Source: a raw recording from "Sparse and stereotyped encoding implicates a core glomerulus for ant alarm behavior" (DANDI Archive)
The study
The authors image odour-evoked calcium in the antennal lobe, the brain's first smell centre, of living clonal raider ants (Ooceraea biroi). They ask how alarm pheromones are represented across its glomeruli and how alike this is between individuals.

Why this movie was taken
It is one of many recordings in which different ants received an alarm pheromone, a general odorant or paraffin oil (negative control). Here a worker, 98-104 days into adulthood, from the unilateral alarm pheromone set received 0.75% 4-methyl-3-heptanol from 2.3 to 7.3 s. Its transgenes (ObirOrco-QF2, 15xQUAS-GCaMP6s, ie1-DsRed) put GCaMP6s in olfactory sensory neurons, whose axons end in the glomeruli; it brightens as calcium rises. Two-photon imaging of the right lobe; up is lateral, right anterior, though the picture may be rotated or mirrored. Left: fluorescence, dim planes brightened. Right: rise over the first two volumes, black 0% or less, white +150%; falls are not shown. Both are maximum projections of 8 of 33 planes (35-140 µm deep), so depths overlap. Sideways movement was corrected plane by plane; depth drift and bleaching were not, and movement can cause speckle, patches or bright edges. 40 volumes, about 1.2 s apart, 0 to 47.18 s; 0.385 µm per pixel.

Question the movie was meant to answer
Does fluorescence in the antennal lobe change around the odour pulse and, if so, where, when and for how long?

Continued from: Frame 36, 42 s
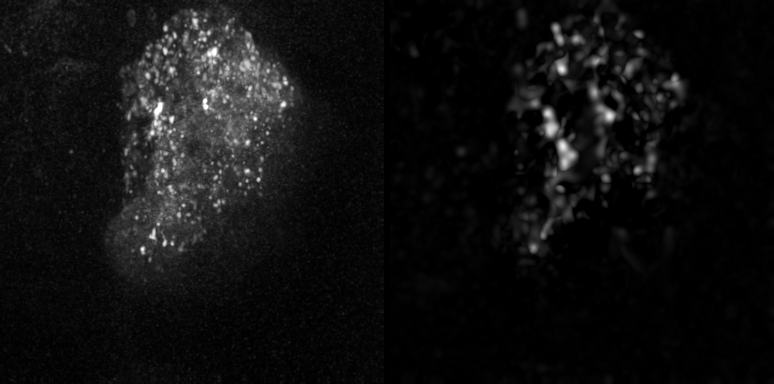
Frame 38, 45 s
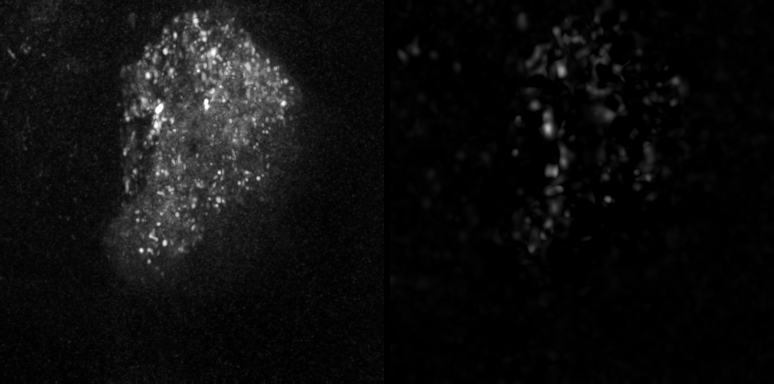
The brain has probably held its displaced position until about 44 s, then swung partway back toward rest by 45 s, some 37 seconds after the pheromone pulse. The widespread rise barely changes at first, apart from slight strengthening along the lobe's far edge, then drops steeply across the lobe within one volume. Shared firing that stopped could end this way, since falls of about two-thirds are near what GCaMP6s allows between volumes, so speed alone does not decide it.

The arrangement does. The lower patch beside the bright terminal clusters shrinks to a streak and the blocky spot beneath it strengthens, much as at 39 s, and the whole lobe matches its 39 s appearance closely. Recovery of that arrangement, while terminals reappear in the lower lobe's fluorescence and the dark gap beside the clusters widens, supports recurring movement and strengthens the 42 s reading. Small processes outside the lobe gain a clearer rise trace, so return to rest is incomplete. The upper patch loses about half its rise but persists; nothing ties it to the odour.

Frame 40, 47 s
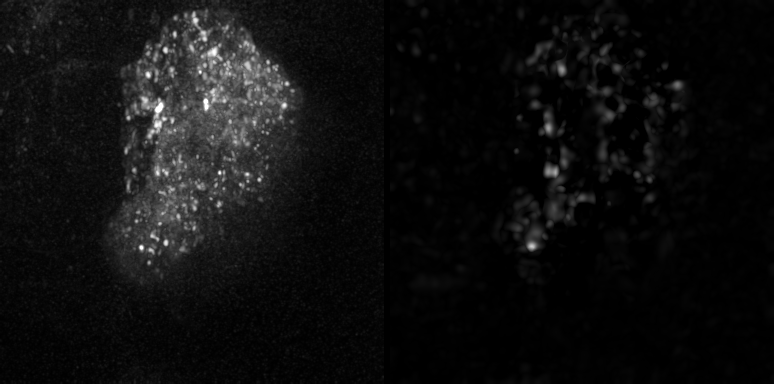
The brain has probably swung out at 46 s and partway back by 47 s, about 40 seconds after the pheromone pulse, with no shared calcium rise in the sensory neurons. The lower patch beside the bright terminal clusters regains its wedge and then narrows, while its upper neighbour brightens and dims again. The blocky spot below grows at 46 s and holds at 47 s; it was almost absent before 35 s, so it behaves differently from the recurring patches, but it comes far too late to be tied to the odour. A bright spot at the lobe's lower end returns at 46 s and persists at 47 s. It has come and gone since 2 s, so terminals moving in and out of the imaged planes explain it better than one glomerulus firing late.

Overall, this recording shows no clear rise locked to the odour in place, onset or duration. The recurring patches outlast the pulse and mostly follow movement. A weak response, or one confined to the few glomeruli expected for an alarm pheromone, could be hidden by that movement, so the ant's sensory neurons cannot be called unresponsive to 4-methyl-3-heptanol.

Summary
Odour binding to Orco-containing receptors makes antennal sensory neurons fire, and calcium enters their terminals in the antennal lobe's glomeruli, where transmitter release drives projection neurons and local interneurons. GCaMP6s reports only this sensory input. At 0 s the resting terminals formed a dense, speckled lobe with bright clusters along one edge and a ring-like patch, probably a glomerular rim. The brain was apparently moving already: the lobe changed almost as much between 0 and 1 s as between 0 and 2 s. During the pulse the sensory neurons showed no strong, shared rise; a compact spot near the top and an interior patch were clearest at about 5 s. Stronger patches grew from 12 s, after the pulse, then repeatedly faded and recovered (16 to 22 s, 27 to 31 s, 34 to 47 s), with the widest spread at 36 and 42 to 44 s. Their outlines recurred as processes outside the lobe came and went, so terminals were probably moving through the imaged depths. The lobe's mean fluorescence also sank by about 15% by 34 s, from bleaching or drift. The tissue had not fully returned to its starting position by 47 s.

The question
Fluorescence does change, but the movie only partly answers the question. It gives no evidence of a strong, lobe-wide sensory response, nor would one be expected: in younger ants of this species only a small fraction of the roughly 500 glomeruli answers alarm pheromones (PMC11265976). The compact spot and interior patch at about 5 s are the best local candidates. Both return without following the odour, and the compact spot was already changing before it, so I cannot assign an onset or duration. In another recording of this ant with the same odour, a rise near the lobe's far edge began by about 3.6 s, lifted local fluorescence by 13 to 21% and faded over the next ten seconds or so. Here the corresponding area changed by no more than about 4% during the pulse. The strongest rises come later, at 12 to 22, 36 and 42 to 44 s, and are better explained by movement. The near-blank volumes at 27 and 29 s argue against lasting calcium in most patches, although sinking fluorescence makes late rises look smaller. A weak response, or one confined to few glomeruli, could be hidden by movement, or by depth overlap and unshown planes.

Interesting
1. Movement precedes the odour. The step in the rise map at 2.4 s, close to valve opening, comes largely from using the first two volumes as baseline, so it is not good evidence that the ant reacted to the pheromone or airflow. I am fairly sure of movement before the pulse; its cause is very uncertain. A longer baseline, with antennae and muscles filmed during repeated pheromone and paraffin oil pulses, would test for a reaction.

2. Parts of the lobe change out of step. Uneven deformation could cause this, but each volume takes about 1.2 s to scan, so planes at different depths also catch one movement at different moments. Many patches reverse from one volume to the next, so the true rhythm may be faster than the sampling. The edge at the lower end sits only about 1 µm farther out after 36 s, and not at 22 s, so I do not infer swelling. Faster volumes with a calcium-independent label and heartbeat recording could separate these.

3. The upper patch beside the bright clusters persists through most volumes when its neighbours fade, but from 24 s the fluorescence there is about as bright as at rest or dimmer. A displaced edge of the bright clusters is therefore likelier than lasting calcium in a few terminals; my confidence in calcium is low. A small blocky spot below it instead grows only after about 35 s, too late to tie to the odour; its cause is unknown. Three-dimensional registration, a ratiometric reference and repeated odour and control trials in the same ant would test both.

